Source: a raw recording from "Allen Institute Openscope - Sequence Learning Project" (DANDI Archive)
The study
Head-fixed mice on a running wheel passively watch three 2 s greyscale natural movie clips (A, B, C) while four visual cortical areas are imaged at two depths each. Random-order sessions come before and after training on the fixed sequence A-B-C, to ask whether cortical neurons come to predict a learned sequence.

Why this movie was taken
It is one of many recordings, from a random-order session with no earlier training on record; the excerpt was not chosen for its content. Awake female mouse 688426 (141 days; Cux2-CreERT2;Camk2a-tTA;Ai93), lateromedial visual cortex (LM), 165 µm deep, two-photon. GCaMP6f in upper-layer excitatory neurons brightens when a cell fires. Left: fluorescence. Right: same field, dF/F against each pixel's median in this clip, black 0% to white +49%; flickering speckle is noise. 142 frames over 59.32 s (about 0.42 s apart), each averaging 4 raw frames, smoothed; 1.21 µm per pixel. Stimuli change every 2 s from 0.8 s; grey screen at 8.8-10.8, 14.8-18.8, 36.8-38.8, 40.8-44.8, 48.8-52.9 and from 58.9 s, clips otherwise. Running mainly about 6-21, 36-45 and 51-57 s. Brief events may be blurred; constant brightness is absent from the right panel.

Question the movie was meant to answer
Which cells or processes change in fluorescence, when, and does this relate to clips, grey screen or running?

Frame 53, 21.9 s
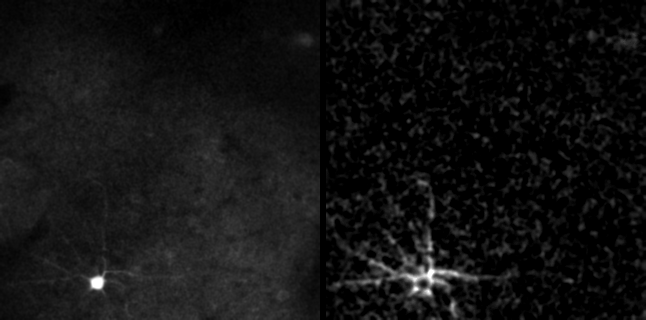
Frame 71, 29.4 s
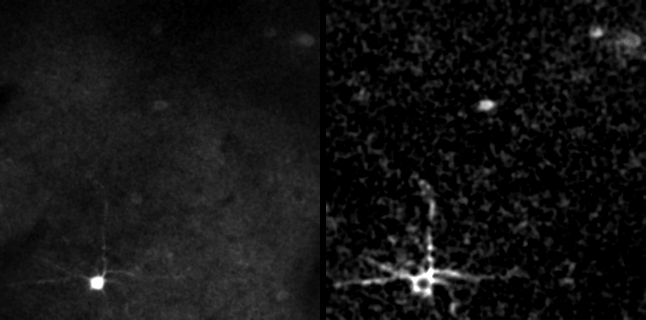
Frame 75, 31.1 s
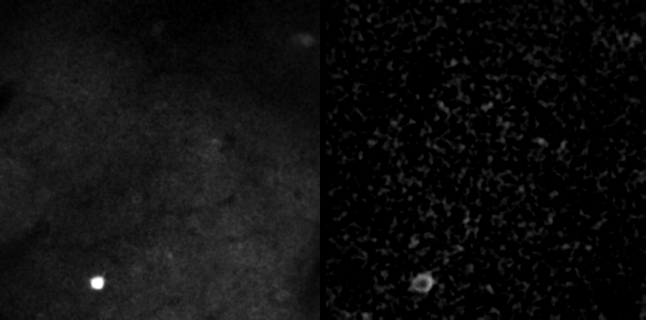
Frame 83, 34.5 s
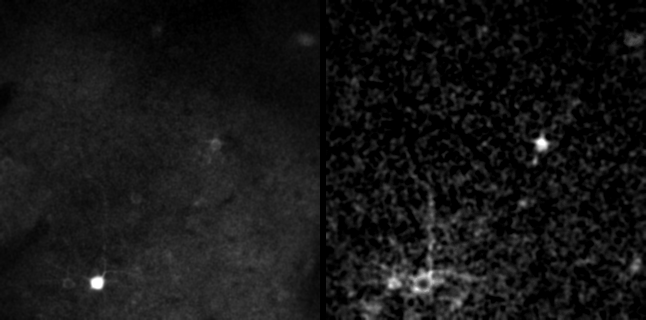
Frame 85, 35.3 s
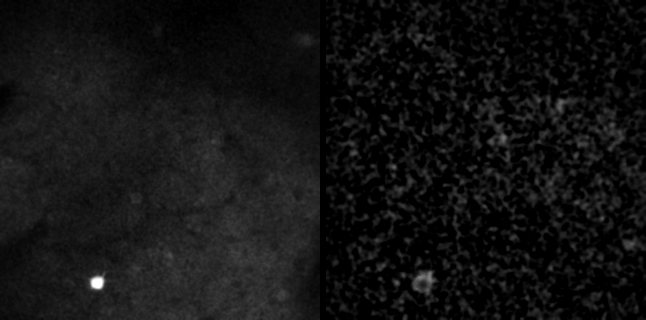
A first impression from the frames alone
One sub-somatic spot flashes three times, the last time with a thin curved process and no visible soma. Frames: a compact spot, far smaller than a soma, lights at 20.2 s and 43.8 s at what looks like the same place. At 49.6 s that place is the bulbous end of a thin curved process running toward the left edge. Neighbouring cells and the bright neuron's tree are dark at these samples, so it is not one of that neuron's dendrites flashing with it. Repetition at one place argues against speckle. The notes do not mention it. Inference: a stretch of dendrite or axon crossing the plane, or the top of an apical dendrite of a deeper cell. If the parent cell's other branches were silent, it would be a local dendritic event. The three events span clip and grey, and both running and rest just before running.

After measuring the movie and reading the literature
Tiny spot flashes separately from its neighbouring fibre
In one mouse's visual cortex, a spot about as narrow as the processed images can show lights up repeatedly at the visible end of a thin nerve fibre, sometimes without the fibre, and weaker flashes recur at the same place four days later; whether spot and fibre belong to one cell is not known.

Whether the spot and the fibre beside it belong to one cell could not be tested: that needs the uncropped full-rate session, the deeper plane or a structural stack.

What is seen: near the left edge of this upper-layer LM field a thin curved neurite, visible for about 25-30 µm, runs in from outside the crop and ends at a tiny spot. All three flashes named by the first reader are real, in both panels, at one place to within a pixel, reaching 16 noise SD; the two large ones decay over 1-2 s. The stills missed half the events. With templates that exclude the event being scored, six are clear: two process mode (10.9, 49.6 s), two spot only (16.0, 24.4 s, one frame each), two mixed (18.9-19.8, 43.8-44.6 s) with spot-only frames at 18.9, 43.8 and 44.6 s. Grouped without templates, spot frames carry 60 ± 17 units on the process where the process-mode ratio predicts about 640. The bright neuron's tree was silent throughout.

The same field four days later shows two weak flashes of each kind at the predicted point; 0 of 600 random positions did so, but the count is sensitive to one-pixel placement. That is one testable movie of one.

Against a one-cell reading: 2 of 60 displaced positions also produced pure frames of both kinds, spot and process-tip centres differ by about 1 px, and 2 of 4 process events show no extra spot signal. For it: 2 of 4 process events fall in the rare spot-on periods (p about 0.03, post hoc). I put a local compartment on one neurite at about 50% and two neurites meeting in projection at 38%. Spine, dendritic hot spot or bouton cannot be told apart, because the spot is at the processed resolution limit. The spot led the fibre by one frame in 2 of 4 process events, with counterexamples; that is an anecdote.

Could processing produce it? Smoothing and shrinking set the apparent size, four-frame averaging blurs order within 0.4 s, and the crop hides the parent. None would make a spot repeatedly light without the process at a fixed place. Axial movement might; frame similarity and local shifts show none, but that proxy was not calibrated. Six events are too few to relate to clips, grey or running.

Single-spine and isolated-branch events in awake cortex are published with far better resolution (PMC6821494), the two modes follow from known spine and spike calcium (PMC6664352), and unshared bouton events are known (PMC12488484). Neither the record nor any paper I found from this dataset mentions this. It is one more example of a known kind.

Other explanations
(a) Two different neurites meeting in the image at the end of the curved process: about 38%. FOR: separable signals, ~1 px centre offset, dense labelling. AGAINST: coincidence of place; 2 of 4 process events within spot-on periods (p about 0.03, post hoc); both return together 4 days later, although two fixed neurites would do so as well. 
(b) One uniform neurite whose process disappears by axial movement or low signal: about 8%. AGAINST: spot frames carry 60 ± 17 units on the process where the process-mode ratio predicts about 640; image similarity and local shifts are not distinctive in those frames, but the proxy's axial sensitivity was never calibrated; both modes occur during running and near rest. Control: the bright neuron's nine dendrite patches had one local-only frame in all, though their ratios still varied (CV 14-46%). 
(c) The bright neuron's dendrite: below 1%; its tree was silent. 
(d) Noise, speckle, registration: below 1%. 
(e) Non-neuronal signal: about 2% (inference from driver line and fast decay). 
(f) Branch of an in-field soma: not shown; best seed correlations 0.41 (spot) and 0.47 (process) with no convincing soma. A parent outside the crop is untested.

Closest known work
PMC6821494 (opened), nearest: awake mouse motor cortex, soma, dendrite and single spines imaged at ~15 Hz; reports activity restricted to single spines and to isolated branches, rare in L2/3, most events global. Same: local versus wider events in awake upper-layer cortex. Differs: known soma and resolved spines there; here LM, passive viewing, unresolved spot. 
PMC6664352 (opened; review): synaptic calcium stays in the spine, back-propagating spikes invade spine and shaft; predicts both modes. 
PMC12488484 (opened): boutons on one identified axon with unshared events, ~35% early in training; supports the bouton version, in striatum. 
PMC6974354 (abstract only): V1 layer 5 tuft signals widespread and correlated. 
PMC10192216 (passages read): same line, dendritic regions tracked over days. 
LEFT AS NEW: only one example in this LM recording, with weak recurrence at 4 days.

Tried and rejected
Speckle or misregistration. Bright neuron's dendrite. Nearby ring-shaped soma at (8,163): no matching rise, |z| at most 1.6 in the listed frames. Parent soma by seed correlation: none. Axial-motion PCA was dominated by cell activity and not used. Size test uninformative: spot 3.75 µm, process 4.6, bright dendrite 4.1. Same-frame template fit replaced by leave-event-out. My earlier claim that the spot leads by 0.4-0.8 s was cut to about 0.4 s, because the process is already up at frame 47. The first reader's order (spot, spot, then process) is rejected: the process is lit at 10.9 and 19.4-19.8 s. A generic small-spot detector in other fields found repeating spots in 3 of 4 movies, but some are noisy or soma-sized, so they are not counted.

